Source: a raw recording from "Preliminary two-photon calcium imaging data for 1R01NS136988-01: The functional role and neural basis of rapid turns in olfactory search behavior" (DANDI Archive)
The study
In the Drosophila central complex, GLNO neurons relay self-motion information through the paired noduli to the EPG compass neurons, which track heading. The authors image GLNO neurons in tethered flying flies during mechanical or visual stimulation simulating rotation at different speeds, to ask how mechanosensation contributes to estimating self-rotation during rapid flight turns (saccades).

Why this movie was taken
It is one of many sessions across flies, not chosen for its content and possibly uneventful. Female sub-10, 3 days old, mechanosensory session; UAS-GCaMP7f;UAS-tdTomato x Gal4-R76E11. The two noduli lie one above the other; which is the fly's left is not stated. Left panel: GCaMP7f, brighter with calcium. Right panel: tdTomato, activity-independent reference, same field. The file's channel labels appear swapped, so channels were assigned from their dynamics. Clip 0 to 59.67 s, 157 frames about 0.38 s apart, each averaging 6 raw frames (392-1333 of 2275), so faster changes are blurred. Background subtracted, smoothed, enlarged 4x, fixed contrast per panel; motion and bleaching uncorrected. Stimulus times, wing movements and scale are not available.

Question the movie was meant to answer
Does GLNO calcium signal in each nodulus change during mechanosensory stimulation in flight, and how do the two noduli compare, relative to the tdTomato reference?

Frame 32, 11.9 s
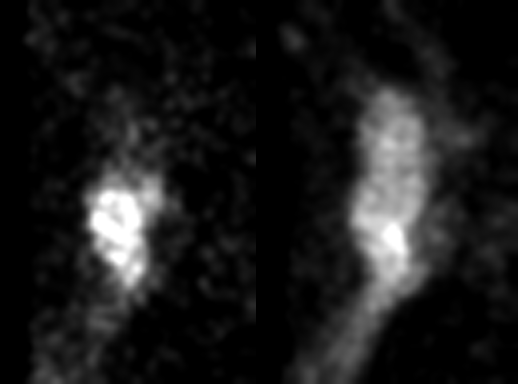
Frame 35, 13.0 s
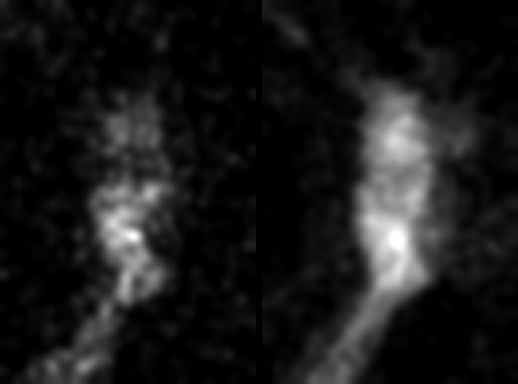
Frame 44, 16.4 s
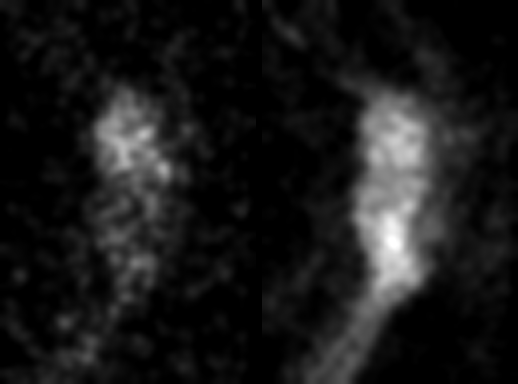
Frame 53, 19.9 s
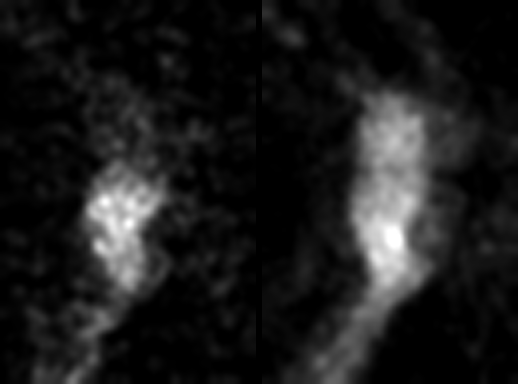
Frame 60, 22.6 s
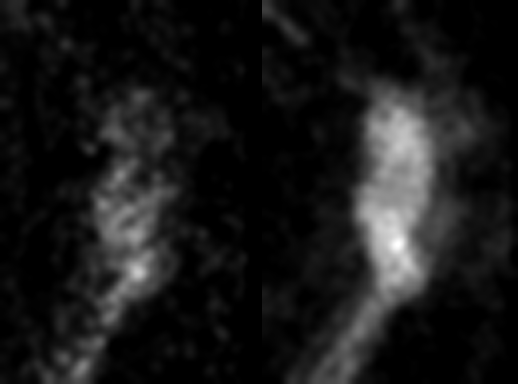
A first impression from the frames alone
Upper nodulus falls below its quiet level while the lower is active, with a weaker reverse dip. Seen: at 11.9, 27.2, 30.6 and 40.5 s the upper GCaMP7f is dimmer than in lulls such as 15.3 or 25.2 s, while tdTomato there is nearly unchanged. The notes estimate about a fifth, and a smaller reverse dip. Inference: resting GLNO cells may have tonic calcium that is lowered during opposite-side activity, making the signal bidirectional rather than merely rectified. The unequal dip could be biological, or could be masked in the lower arbor by its brighter label and scattered light.

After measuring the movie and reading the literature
One nodulus dims while its partner is active
In a flying fly, turn-signal nerve endings on one side of the brain's compass system look about a fifth dimmer while the other side is active than in quiet moments, but a simulated signal that never goes below its own resting level, seen through a slow calcium dye, gives dips of similar size, so true suppression is not shown.

GLNO neurons bring rotation signals to the two noduli. Does each side only switch on for its own turns, or is it also pulled down when the other side is active?

The key tests, true rest and stimulus- or wing-aligned averages, cannot be run, and the one decisive test I could run came out against the stronger claim. In simulations matched to this movie, a rectified signal with no undershoot, blurred by indicator decay, gives an average apparent dip of 19%, onset falls in 77% of events and the recorded recovery. With raw-trace matching it is still not rejected (P 0.10 upper, 0.51 lower).

The observation itself is sound. Upper GCaMP averages 53.8 units over 28 frames with the lower active, against 68.2 over 40 lull frames, a 21% drop; tdTomato changes 0.6% and 0 of 141 circular shifts match it. All four named frames show it, and 6 of 7 onsets. Selecting frames on the ratio shrinks it to 16%. It is not explained by background, motion, bleaching, saturation or clipping. tdTomato co-varies with GCaMP in its own nodulus, so the reference is imperfect. The reverse dip is 17%, and no difference between sides is shown.

It recurs in at least one direction in four of five other movies on raw signals, three of five on ratios, and in both directions in two of five raw. Flies 01 and 22 contribute negatives, as does one direction in the same fly. Onsets fall in 36 of 48 events over six movies, about what the rectified model predicts. Strict onsets are few and mixed.

Averaging matters. Six raw frames per picture plus slow GCaMP7f can hide brief bouts in a lull and carry residual calcium into it, raising the "quiet" level. The 60 s excerpt leaves few clean events. Both could create the dip without suppression.

What is seen is that lulls are not a floor: calcium between bouts lies above the level reached during opposite-side activity. Whether tonic activity is being lowered, and by inhibition or withdrawn drive, is untested. I give rectification with contaminated lulls about 55% and push-pull about 40%; a small suppression also fits main, a larger one less well. Visual fly 23, the strongest case, yielded too few matched simulations to judge.

The record reports no result. The nearest opened paper, PMC5440168, shows P-EN noduli flip-flopping and P-ENs hyperpolarising for the non-preferred turn. What would be new is the same in the GLNO input terminals in flight, and an unopened 2023 GLNO preprint, cited in PMC11703117, may already show it. The practical lesson is to avoid taking either the lull or the minimum as baseline without stimulus times.

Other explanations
1. Push-pull with tonic calcium actively lowered, about 40%. For: 36 of 48 onset falls; recovery after lower bouts; fly 23 dips are large both ways and hold under ratio selection. Against: matched rectified simulations do as well; dip does not grow with lower strength (r 0.01, a check, compatible with a floor); strict onsets too few and mixed. Fly 23, the strongest case, could not be tested against the rectified model (9 accepted runs).
2. Subtraction, crosstalk or electronics, under 3%: background uncorrelated with lower (r -0.08), static tract falls 1.7 units vs about 14; scatter would brighten the upper nodulus.
3. Motion or focus, under 3%: tdTomato unchanged; shifts up to 1 native pixel.
4. Bleaching, under 1%: both halves show it.
5. Display floor clipping: excluded for the upper ROI, 0% of pixels at the floor. Saturation affects the driver side only.
6. Unequal label or scatter explaining asymmetry: not needed, asymmetry is unproven.
7. Lulls are themselves a driven state: cannot be excluded, stimulus and wing traces are missing.

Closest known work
NEAREST OPENED: PMC5440168. P-EN calcium flip-flops between the noduli during turns in walking flies, and single P-ENs depolarise for one turn direction and hyperpolarise for the other. Same: alternating noduli, bidirectional turn signal. Differs: the postsynaptic cell, walking, F as the lowest 10%. Left as new, if real: the same in GLNO input terminals in flight.
NOT OPENED: Hulse et al. 2023 bioRxiv, 'A rotational velocity estimate constructed through visuomotor competition...', not returned by search, known here via its citation in PMC11703117 as showing GLNO rotational velocity signals. From memory only, it proposes reciprocal inhibition; it may already plot this.
PMC10175609 (opened): locust CL2 rise and fall about baseline with turn direction; predicts GLNO/TN excitation or inhibition.
PMC7793622 (opened): LNa nodulus inputs tuned to airflow direction; PFN targets excited or inhibited. Different cells, non-flying.
PMC11703117 (opened): model, cites GLNO as rotation source.
PMC10705278 (opened): LNOa single-peaked airflow tuning.
PMC9477501 (opened): GLNO-to-PEN wiring; no GLNO physiology in the passages read.

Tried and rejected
Rejected as sole causes: background subtraction, motion, bleaching, saturation, floor clipping. NOT rejected: rectification plus decay. An early simulation with one threshold (-9 +/- 4%) seemed to exclude it; wider and matched ones did not. 20th-percentile floor test: -12% in main, simulations reach -16% at their 5th percentile, inconclusive. Time-matched dip: -20% raw but -14% on ratio, within simulations. Main onset fall of -24% (ratio, 5 events) is at or beyond the 5th percentile of pooled simulations, but the strict version is not at every threshold. Side asymmetry: not significant. Not run because data are lacking: stimulus- or wing-aligned averages, a true resting period, full frame rate, left-right identity, silencing.

